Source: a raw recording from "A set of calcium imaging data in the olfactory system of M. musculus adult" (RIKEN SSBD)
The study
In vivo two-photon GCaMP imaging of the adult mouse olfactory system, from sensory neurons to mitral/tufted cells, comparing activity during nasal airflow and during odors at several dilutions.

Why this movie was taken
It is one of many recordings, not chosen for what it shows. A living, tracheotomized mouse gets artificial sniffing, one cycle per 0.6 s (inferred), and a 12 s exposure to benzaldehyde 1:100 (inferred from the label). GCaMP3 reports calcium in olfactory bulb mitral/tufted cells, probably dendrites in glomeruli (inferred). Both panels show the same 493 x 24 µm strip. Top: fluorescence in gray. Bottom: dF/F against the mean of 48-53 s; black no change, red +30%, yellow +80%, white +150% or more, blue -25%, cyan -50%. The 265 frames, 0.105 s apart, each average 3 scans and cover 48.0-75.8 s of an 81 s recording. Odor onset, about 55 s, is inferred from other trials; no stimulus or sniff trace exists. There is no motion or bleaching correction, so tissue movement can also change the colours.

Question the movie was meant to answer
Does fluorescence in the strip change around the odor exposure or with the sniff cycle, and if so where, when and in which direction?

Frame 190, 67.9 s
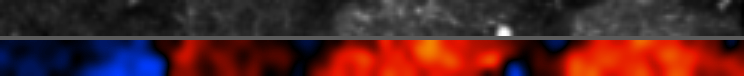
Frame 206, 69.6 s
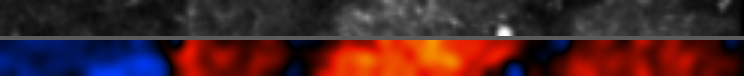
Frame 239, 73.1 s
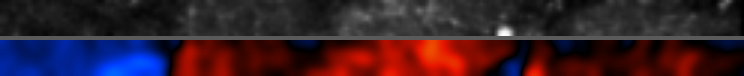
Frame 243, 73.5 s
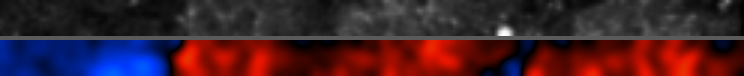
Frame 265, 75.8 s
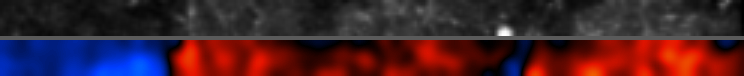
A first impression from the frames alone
Slow, tonic off-like excitation of the middle tuft that outlasts the inferred odor by seconds. Frames: the middle tuft climbs from about +10% at 67.0 s to +32% by 67.9 s, holds near +39% until about 69.7 s, then fades to about +13% by 75.8 s; raw fluorescence brightens too. This plateau exceeds its odor-period bursts, and the notes report it in three repeats. Known: sniff-driven input should pulse and GCaMP3 clears within a fraction of a second, so a seconds-long smooth plateau needs a lasting drive. Inference: release from inhibition, slow glutamate or metabotropic input, or recurrent excitation in the tuft. It is also possible that the sensory axons themselves have an off response.

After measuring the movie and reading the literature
A smell patch switches on after odor ends
In four of four trials of one imaging field, when a 12-second benzaldehyde exposure ended, one patch of mouse smell-relay dendrites became brighter than at any time during the odor, stayed raised for seconds, and pulsed with the artificial sniffs only about a third as strongly as before the odor.

What could not be tested comes first: odor duration, blanks, air-valve controls and sensory input are all missing, and the four trials are one field and one odor. The cause is therefore inferred.

When benzaldehyde leaves, the other glomeruli dim, but one tuft brightens. In the main movie it goes from 0.13 before the inferred offset to 0.39, then fades to 0.17. The peak exceeds the tallest odor burst in 4 of 4 trials. It does so for all 38 frames of 68-72 s in three trials but only 23 of 38 in the main movie. The half-rise keeps a 12.2-12.4 s interval from each trial's own odor onset, which varied by 0.35 s. That favours odor offset over clock time, on four points only.

Tissue or display artefacts do not explain it. Neighbours fall, maps repeat, nothing in the tuft saturates, imposed shifts do nothing, and the gray panel agrees. Averaging three scans blurs a sniff cycle little, and equally before and after.

The reader argued that a smooth plateau needs lasting drive. Measurement supports most of this. Sniff pulsing in the tuft falls to 0.29-0.37 of its pre-odor size, below every pre-odor window in 4 of 4 trials, even with frequency left free, while the right glomerulus pulses three to five times more than before odor. Yet some coherent pulsing remains. An indicator ceiling is opposed at matched level in two trials and untested in two. The right glomerulus's phase jumps by about 100 degrees at offset, so flow may have changed, and its strong pulsing may mean that odor lingers. Left-centre pulsing is also sometimes near the floor, so the loss is not strictly unique.

The best account is an off response of mitral/tufted dendrites, with release from inhibition plus slow local drive the likeliest cause (about 50%). No inhibition below baseline is seen. A sensory-neuron off response (about 25%) and residual odor or a metabolite (about 20%) remain open.

Persistent off responses in such glomeruli are already known; PMC13066794 is nearest, and PMC8474650 finds off responses in output and not input. So the plateau is a new case of a known kind. What is left as possibly new is the weakened sniff pulsing during it, in one glomerulus. The source paper could not be read; the file label suggests that these trials were plotted. Useful tests: vary odor duration, record flow, add blanks, and image the sensory terminals of this glomerulus.

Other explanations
1. Sensory neurons have the off response (recovery from block, rebound), about 25%. For: the blue-left glomerulus bursts and goes quiet within about 3 s, 4 of 4. Against: no large onset burst in the middle tuft. Untested: no input recording.

2. Residual odor or a benzaldehyde metabolite, about 20%. For: the right glomerulus pulses 3-5 times more after odor than before, in 12 of 12 windows of each trial, so odor may linger. Against: the tuft does not pulse similarly; a metabolite held in mucus need not.

3. Flow or valve change at offset, possible for part of the effect. The right glomerulus's pulse phase jumps by about 96-118 degrees between late odor and 68 s and drifts back, 4 of 4. This may be slower air-driven input or a changed pump phase; there is no sniff trace. A full pump stop is excluded.

4. Indicator ceiling explains the weaker pulsing. Matched levels argue against it in 2 of 4 trials: movie 11, 0.044 during and 0.021 after at level 0.18; movie 13, 0.076 at 0.36 during and 0.018 at 0.39 after. In movies 14 and 15 the post level never falls to the odor-period window means (gaps 0.15 and 0.13), so it is not excluded there.

5. Focus or motion, below 5%: neighbours fall while the tuft rises; maps correlate 0.88-0.95 between trials. Axial motion cannot be measured directly.

6. Spill from the bright body: unlikely; it changes 0.12-0.27 and the largest gain is at x 414-432, about 50 um away.

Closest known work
Nearest: PMC13066794 (opened, passages). Two-photon GCaMP6f of mitral/tufted dendrites in mouse glomeruli; distinct groups respond after odor, persist for seconds, and release from inhibition is proposed. Same: structure, off timing, duration. Differs: 5 s odors; a text search for respiration, breathing and phase-locking returned no sniff-locking analysis. Left as new: the weaker sniff pulsing during the plateau.

PMC8474650 (opened, passages): 28 of 500 output glomerular measurements had on and off responses, 2 of 500 off only, not seen in input. Same: on plus off in glomeruli. Differs: 3 s pulses; sniff locking not examined in the passages read.

PMC4219419 (opened, passages): occasional off responses in mitral cells, none in almost 1000 external tufted cell-odor pairs; these are cell responses, not glomeruli.

PMC3610170 (opened, passages): apparent offset responses in awake mice explained by sniff bursts; here sniffing is artificial.

PMC3432043, PMC7378796, PMC5179112 (search only): respiration locking; not opened, so they may report similar loss of locking. Patterson et al. 2013, cited in PMC13066794; not opened.

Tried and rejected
Lateral motion: no effect. Repeated frames: none. Saturated pixels in the tuft: none. Fixed clock time: the rise follows onset, but n=4 with 0.35 s of jitter. A shift of sniff frequency hiding the pulsing: rejected with a free-frequency fit. Indicator ceiling: matched in 2 of 4 only.

Against my reading: residual coherent pulsing; the right glomerulus, my positive control, is itself weak in movie 11 at 70-72 s (0.024, still above its pre-odor maximum); its phase jumps at offset; left-centre pulsing is at or near the floor at 70-72 s in movies 14 and 15. The far-left baseline pulsing is too small to judge. My first report gave the drift as 0.4 um; it is about 1.3 um.

Display and averaging: three-scan averaging (0.105 s) blurs a 0.6 s cycle little and equally in all periods; the 4 um blur mixes the tuft only with near neighbours; the colour scale was checked against the gray panel. The excerpt ends at 75.8 s, so the full decay is unseen.

